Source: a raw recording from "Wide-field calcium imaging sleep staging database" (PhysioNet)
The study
A collection of widefield GCaMP recordings from 12 mice at 16.81 Hz, with each 10 s epoch scored by the authors as wake, NREM sleep, REM sleep or artefact. The name indicates it was assembled for sleep staging from calcium images.

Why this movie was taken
It is one minute of one recording from mouse Ms3, among many similar ones. The minute was picked to hold a change of scored state if there was one, not for what it shows, and may be uneventful. The authors scored 0-30 s as REM sleep and 30-60 s as awake. The whole dorsal cortex is imaged live; the front appears to be up. Grey level reports the GCaMP calcium signal relative to baseline: mid-grey is baseline, white +2.9%, black -2.9%; outside the brain is black. One fixed contrast is used throughout. No stimulus is mentioned. There are 504 frames over 60 s (about 0.12 s each), each the mean of 2. Images are enlarged 4-fold; scale is not recorded. Single cells are not resolved. The whole-brain mean appears to have been removed, so shared slow waves are hidden and regions can look opposed.

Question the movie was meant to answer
What spatial and temporal patterns of cortical calcium signal are seen in this minute, and do they differ between epochs given different state scores?

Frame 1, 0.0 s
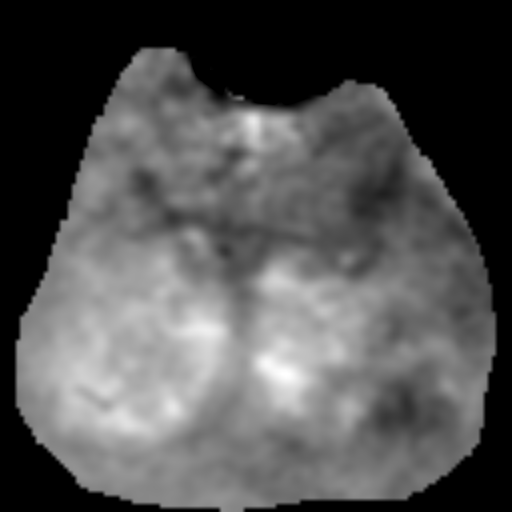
The system is the dorsal cortex of a living mouse: frontal and motor areas in front, somatosensory cortex to the sides, and visual and retrosplenial cortex behind, in two hemispheres flanking the midline. When neurons fire, calcium enters through voltage-gated channels and binds GCaMP, so each point reports the pooled activity of many cell bodies, dendrites and axons, smoothed by the sensor's slow kinetics. Callosal and shared thalamic connections usually keep matching areas of the two hemispheres correlated, while brainstem and basal forebrain acetylcholine and noradrenaline set the cortical state. In REM sleep acetylcholine is high and noradrenaline nearly silent; on waking, noradrenaline returns. The minute asks whether the calcium maps change across that transition.

The mouse is scored as in REM. Its posterior cortex is active relative to its frontal cortex: signal is raised beside the posterior midline, probably in retrosplenial and medial visual areas, and across much of the left posterior hemisphere, while lateral frontal and posterolateral patches on the right lie below baseline. The hemispheres are therefore only partly matched. Other widefield studies report retrosplenial activation in REM, which fits, but one frame cannot establish it. Because the brain-wide mean was removed, low regions may be less active than the rest rather than silent.

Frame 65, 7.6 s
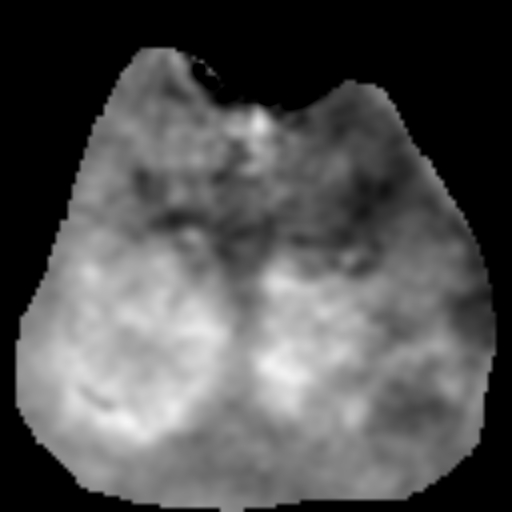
The cortex holds its REM-scored pattern for nearly eight seconds, with posterior activity high relative to frontal and motor areas, and the contrast strengthens by about a sixth. By the end, signal has risen across the left posterior hemisphere, and the right frontal cortex lies lower than at the start. With the brain-wide mean removed, these may be two sides of one change. The growth is not smooth: near 2.8 and 4.6 s high and low areas weaken together for a second or less, then recover in place. The raised strips beside the posterior midline stay put, so the first frame did not catch a passing burst. GCaMP signals from brief firing fade within about a second, so this persistence probably reflects repeated or sustained firing under a steady cholinergic state.

Slow blood-volume change could contribute: other work finds arterioles dilating over tens of seconds of REM [PMC7758068], and haemoglobin absorption can lower fluorescence if incompletely corrected. The right lateral edge, already low at the start, deepens without a left counterpart, so the hemispheres remain mismatched. The frontal midline signal only waxes and wanes, and no clear wave crosses the cortex.

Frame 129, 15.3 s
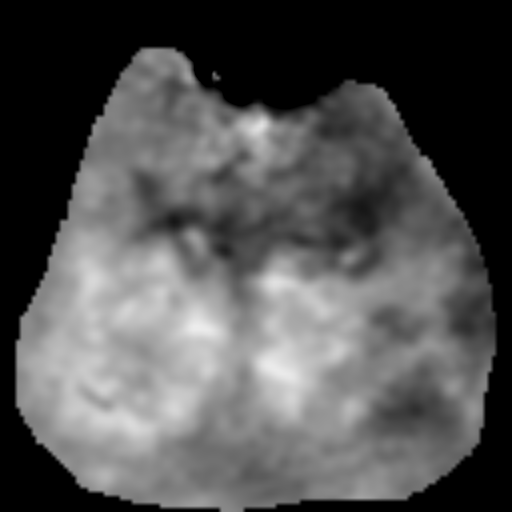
The cortex stays in its REM-scored arrangement, posterior activity high and frontal-motor activity low, now for fifteen seconds without reorganising. Within it, contrast is strongest near 8-9 s. The left posterior hemisphere then eases, its core from about 1.4 to 0.9% above baseline by 15 s, while the strips beside the posterior midline, probably retrosplenial, lose only about a tenth. This suggests the medial activity is the steadier part, perhaps held up by hippocampal and thalamic input during REM, though neither is measured here.

The right posterolateral low patch holds at about 1% below baseline and still has no left partner, so this mismatch is slow rather than a passing event. The frontal midline signal changes shape from moment to moment, seeming to lengthen backward near 12.8 s. It lies beside the flickering edge of the imaged cortex, so this brief change is weak evidence for local firing; a midline vein is also possible. Thin, branching low lines at the frontal-parietal boundary keep their places and look vessel-like, which strengthens the case for some residual blood-volume signal.

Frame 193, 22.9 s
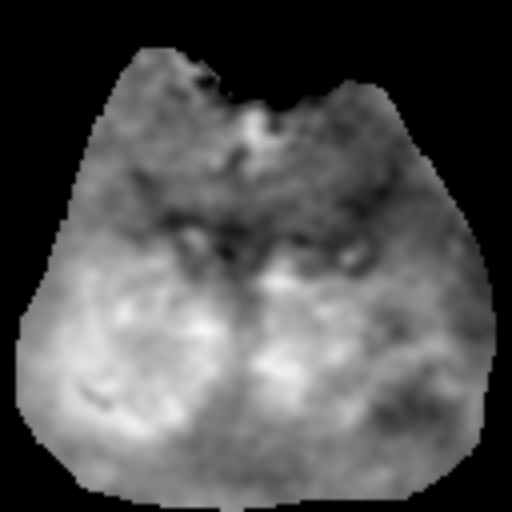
The cortex is still in its REM-scored arrangement, but its strength fluctuates over seconds. The strips beside the posterior midline rise at 16.6, 19.2 and 21.7 s, and each time the right lateral frontal cortex reaches a low, then eases within about a second. The map keeps its shape while its amplitude changes, so this could be one cortex-wide mode strengthening and weakening, perhaps with phasic REM input: in other mice, occipital activity rises after pontine waves and with bursts of eye movement [PMC9653484]. Mean removal could produce the same opposition if all areas share one signal but follow it with unequal gain. The peaks are uneven and too few to establish a rhythm.

The left posterior hemisphere recovers from its earlier easing: by 21.6-22.9 s its rear margin is strongly raised around a less active core, suggesting that neighbouring visual and parietal areas are not equally engaged. The right posterolateral patch deepens somewhat by the end.

The frontal midline signal is strongest at 16.6 and 19.1 s, both posterior peaks, but is not raised at the third, and overall it does not follow the posterior strips. A separate source is likely, and because it borders the flickering edge of the imaged cortex, a vein or edge noise remains as plausible as local firing.

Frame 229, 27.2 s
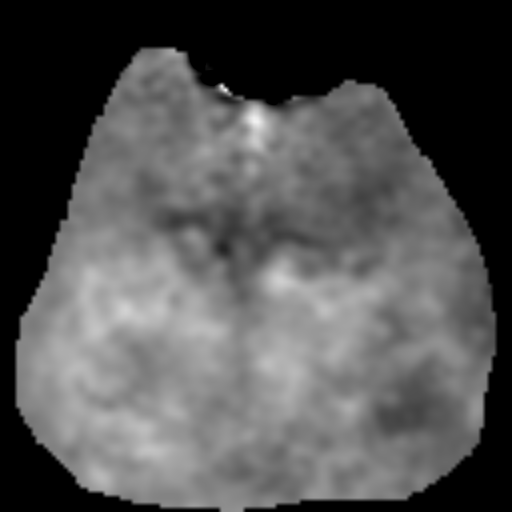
The cortex loses about two fifths of its REM-scored contrast over three seconds, perhaps because the mouse is beginning to wake. The pattern first peaks: at 23.3-23.6 s overall contrast is the highest so far, with the strips beside the posterior midline high and the right lateral frontal cortex again very low, as one coupled mode would predict, though mean removal could still contribute. Posterior signal then declines from about 24.5 s. By 27.2 s the medial strips stand near 1%, half their peak, the left posterior core is near baseline, and frontal cortex is less depressed.

At 26.3-26.8 s the rear margin and right posterolateral edge brighten abruptly, the largest sudden change so far, and fade over about a second. Their edge-hugging shape suggests brain movement, perhaps a REM twitch or an arousal, more than a cortical wave. The REM-like map briefly rebounds during it and then falls again. The decline started earlier, so movement alone does not explain it; waning REM drive with noradrenaline returning, or blood vessels constricting as they do within seconds of waking from REM [PMC7758068], are plausible causes. REM is scored until 30 s, but 10 s epochs cannot time the transition this finely. The right posterolateral patch fades less than the posterior high areas.

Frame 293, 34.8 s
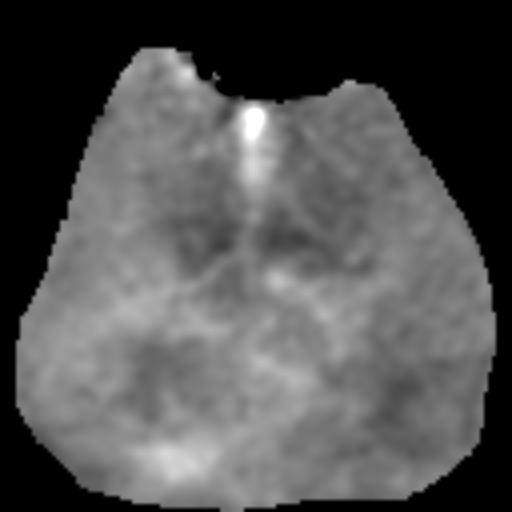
The cortex crosses the scored REM-to-wake boundary gradually, with no abrupt switch at 30 s. Its REM-like map keeps its layout while shrinking from about 60% to 35-40% of its REM strength: the medial posterior strips and the right lateral frontal low level off around 28.5-29 s, then both drift toward baseline. The left posterior core slips slightly below baseline from about 31 s while the medial strips stay raised, so posterior areas do not decline together. The right posterolateral patch becomes shallower and more diffuse, in line with the rest. Fading REM drive as noradrenaline returns would fit, though neither is measured.

A raised patch at the left rear border, absent during the steady REM map, jumps up within a frame or two at 28.3 s, turns low for about half a second near 32.8 s and returns by 33.7 s. Such steps suggest brain movement at the edge rather than cortical firing, and the mouse is probably moving repeatedly.

The frontal midline signal strengthens from about 28 s, drops near 33.3 s and returns at 34.8 s with thin raised lines branching from the midline. That favours the sagittal sinus and its tributaries over local firing. Vessels constrict within seconds of waking from REM [PMC7758068], and less absorbing blood could brighten them; the dip just after the rear patch inverts suggests movement contributes.

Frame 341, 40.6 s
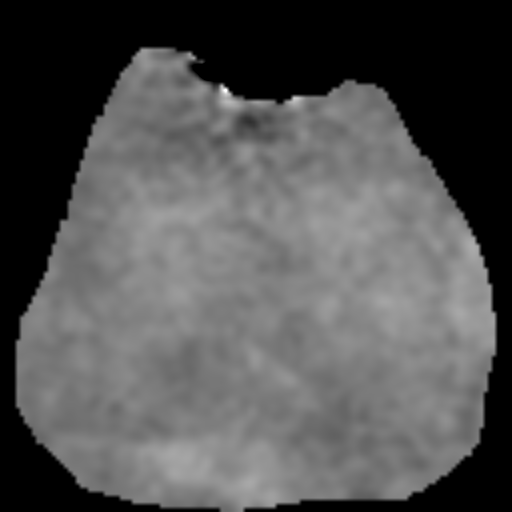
The cortex settles into a much flatter map in the scored wake epoch, with regional activity now closer to the brain-wide mean. At 34.8 s medial motor areas on both sides of the midline lie low and the REM-like map survives at about a third of its strength; most of this remnant goes between 35 and 36 s, a second quick step in its loss. Medial motor depression halves by 37 s, lingers until about 39.5 s, and by 40.6 s central frontal-parietal cortex is slightly raised on both sides. Waking input probably replaces the regionally uneven REM drive, but mean removal would hide any shared rise or fall, so flatter does not mean quieter.

The right posterolateral patch shrinks with the rest and is near baseline by 40.6 s. It deepens only briefly near 37.5 s, when the rear margin brightens abruptly, so brain movement may explain that dip. The left rear patch weakens but outlasts the rest; it lies at the border behind visual cortex and is probably not cortical firing.

The midline signal and its branches fade together, mostly between 35 and 37 s, return faintly, and give way to a low spot at the front. This further favours the sinus over local firing. Its fall alongside the map allows a shared blood-volume component, though movement could also contribute.

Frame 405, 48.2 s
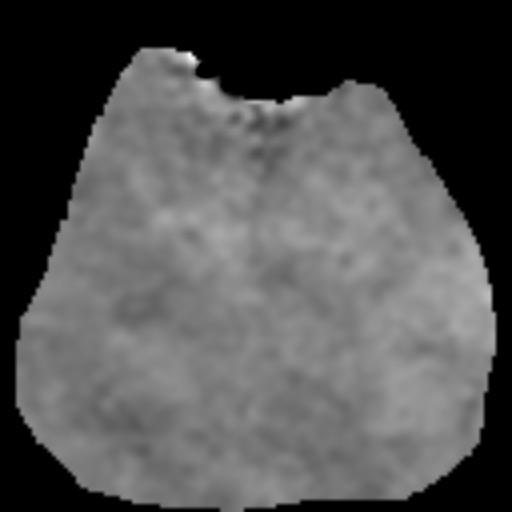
The awake-scored cortex develops a modest regional pattern that reverses the one seen in REM at about a quarter of its strength. After staying nearly flat until 43.1 s, posterior areas on both sides sink below the brain-wide mean, while medial motor and frontal-parietal cortex rises. The contrast is greatest from about 44.5 to 47 s and eases by 48.2 s. A few seconds of motor and somatosensory drive, perhaps from whisking or body movement, could produce this; in other awake mice facial movement goes with raised activity in these areas [PMC9653484]. The match is unusually close, however, with fine vessel-like detail reversing along with the broad regions. That favours the same map changing sign, as one shared neural or blood-volume signal with unequal regional gain would do after mean removal, over a newly recruited motor network. Posterior cortex may therefore be only less active rather than suppressed.

The right posterolateral patch, low during REM, is now raised at 46.9 s, which fits that reversal, although the left side still does not match. The left rear patch falls below baseline at about 45 s.

The midline sinus and its branches are low at 41.9 s and then vary from frame to frame. That flicker is no stronger than in the REM epoch, so it does not show that the mouse is moving; the slower fall may still be vascular.

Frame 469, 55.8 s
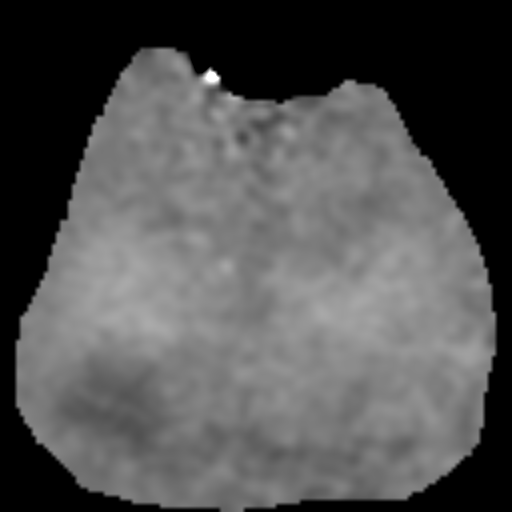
The awake cortex shifts its relative activity from medial motor areas to the sides, in a more bilaterally matched pattern than in REM. Lateral frontal cortex is raised on both sides at 50.7 s. By 53.3-54.5 s the raised zones lie farther back, probably over somatosensory cortex, while medial motor cortex and posterior patches on both sides, probably visual, fall low. Callosal and shared thalamic input could produce this matching, with touch or whisker input during movement driving the raised areas, though behaviour is not measured. The backward shift takes seconds, so it looks more like successive recruitment than a fast travelling wave.

By 55.8 s the right posterior patch has largely recovered, but the left stays low where signal was high in REM. This is not the earlier reversal again: medial motor cortex is low and left parietal-somatosensory cortex high, as in REM, while visual cortex on the left is opposite. The cortex has thus moved to a different map, which one signal scaling up and down would not produce, making regional neural drive the likelier cause. Mean removal may exaggerate the visual dip. The mottled frontal midline varies no more than it did in REM, so it says little about movement.

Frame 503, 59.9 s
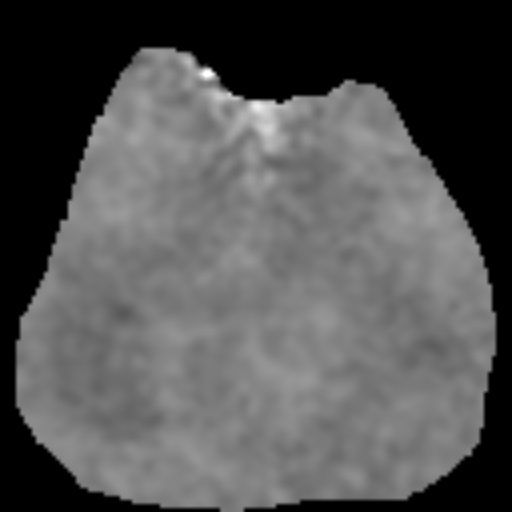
The awake cortex holds its lateral somatosensory pattern until about 56.5 s, then relaxes toward a flat map. At 56.5 s the probable somatosensory zones on both sides are still raised, as they were at 55.8 s, while posterior, probably visual, patches lie low, the left more deeply. The right patch dips again after its recovery at 55.8 s. The left stays low at 57.1 s, then loses about half its depth within a few frames near 57.4 s as posterior cortex on both sides rises and frontal cortex falls, perhaps a brief shared event or the end of movement-related input. Medial motor cortex dips weakly at 58.6 s; by 59.9 s lateral parietal areas are slightly low on both sides.

The frontal midline brightens, darkens and brightens again within two seconds. Swings of this kind also occurred during the REM epoch, so they point to the sinus or the unstable edge of the imaged cortex and are not by themselves a sign of movement or firing.

Across this minute, the REM-scored cortex holds a strong, uneven posterior-high pattern for about 25 s, whereas the awake-scored cortex, after a remnant that lasts until about 36 s, shows weaker, briefer and often bilateral patterns. One transition, with mean removal, cannot show that state caused the difference.

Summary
Cortical areas share thalamic, callosal and neuromodulatory input, and GCaMP reports their pooled, slowed calcium signal. In this mouse the REM-scored cortex held an uneven map for about 25 s: strips beside the posterior midline (probably retrosplenial and medial visual) and much of the left posterior hemisphere were high, while medial motor cortex, right lateral frontal cortex and a right posterolateral patch were low. The map fluctuated in strength over seconds, with medial posterior peaks (among them 16.6, 19.2, 21.7 and 23.6 s) coinciding with right frontal dips. It lost about two fifths of its contrast between 24.5 and 27.5 s, during which an abrupt rear-margin change at 26.3-26.8 s suggests movement. About a third remained at 34.8 s; most of that went by 36 s. The awake-scored cortex was flat by 40.6 s. It then showed a weak reversal of the REM map (44.5-47 s), followed by a different map with lateral frontal, then probable somatosensory areas raised on both sides from 50.7 to 56.5 s, perhaps during movement. By 59.9 s it was nearly flat again.

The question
The movie answers this partly. The maps differ between scored states: REM-scored frames (0.0, 15.3, 23.6 s) show a strong, sustained, asymmetric posterior-high pattern, whereas later wake-scored frames (48.2, 59.9 s) show weak contrast, with patterns lasting seconds and matched across hemispheres at 53-57 s. High retrosplenial and visual but low motor activity agrees with other REM imaging [PMC9653484]. The change comes in steps, before and after the scored boundary, and frames at 27.2-34.8 s look intermediate, so the cortex does not switch at 30 s. The map may not be exclusive to REM: another recording of this mouse shows a similar one, about a third as strong, for roughly four seconds of an epoch scored NREM. Mean removal hides global changes, so flatter need not mean quieter, and one shared signal with unequal regional gain could create the opposed regions. Blood volume may contribute, and movement mainly at the rear margin. With one transition and no measured behaviour, the movie cannot show that state caused the difference.

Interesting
1. The REM-like map is lost in two quick steps, at 24.5-27.5 and 35-36 s, with a slow decline between. Waking may be a staggered loss of REM drive rather than a switch; blood vessels constricting after REM [PMC7758068] could add to it. High confidence in the pattern, low in the cause. Test: align many transitions to EEG, EMG, noradrenaline sensor and haemoglobin signals.

2. From 0 to 48 s one nearly fixed map rises, falls and reverses sign, fine vessel-like detail included, but the somatosensory map after 50 s is different. The first may be a shared neural or vascular signal with unequal regional gain, which would also make the left-right asymmetry partly a matter of labelling or window clarity; the second looks more like regional neural drive. High confidence in the two maps, low in their origins. Test: repeat without mean removal, compare other REM bouts and mice, and use a calcium-insensitive fluorophore.

3. Vessel-like lines near the frontal-parietal boundary are low in REM (15.3 s), whereas the midline and branches are raised at 34.8 s. In the other recording of this mouse the midline also brightens as its REM-like map fades. REM vasodilation giving way to constriction could leave residual absorption signals, though the left rear patch's abrupt jumps (28.3 and 32.8 s) show that brain movement probably occurs in the same interval. Low to moderate confidence. Test: simultaneous haemoglobin reflectance imaging and motion tracking.

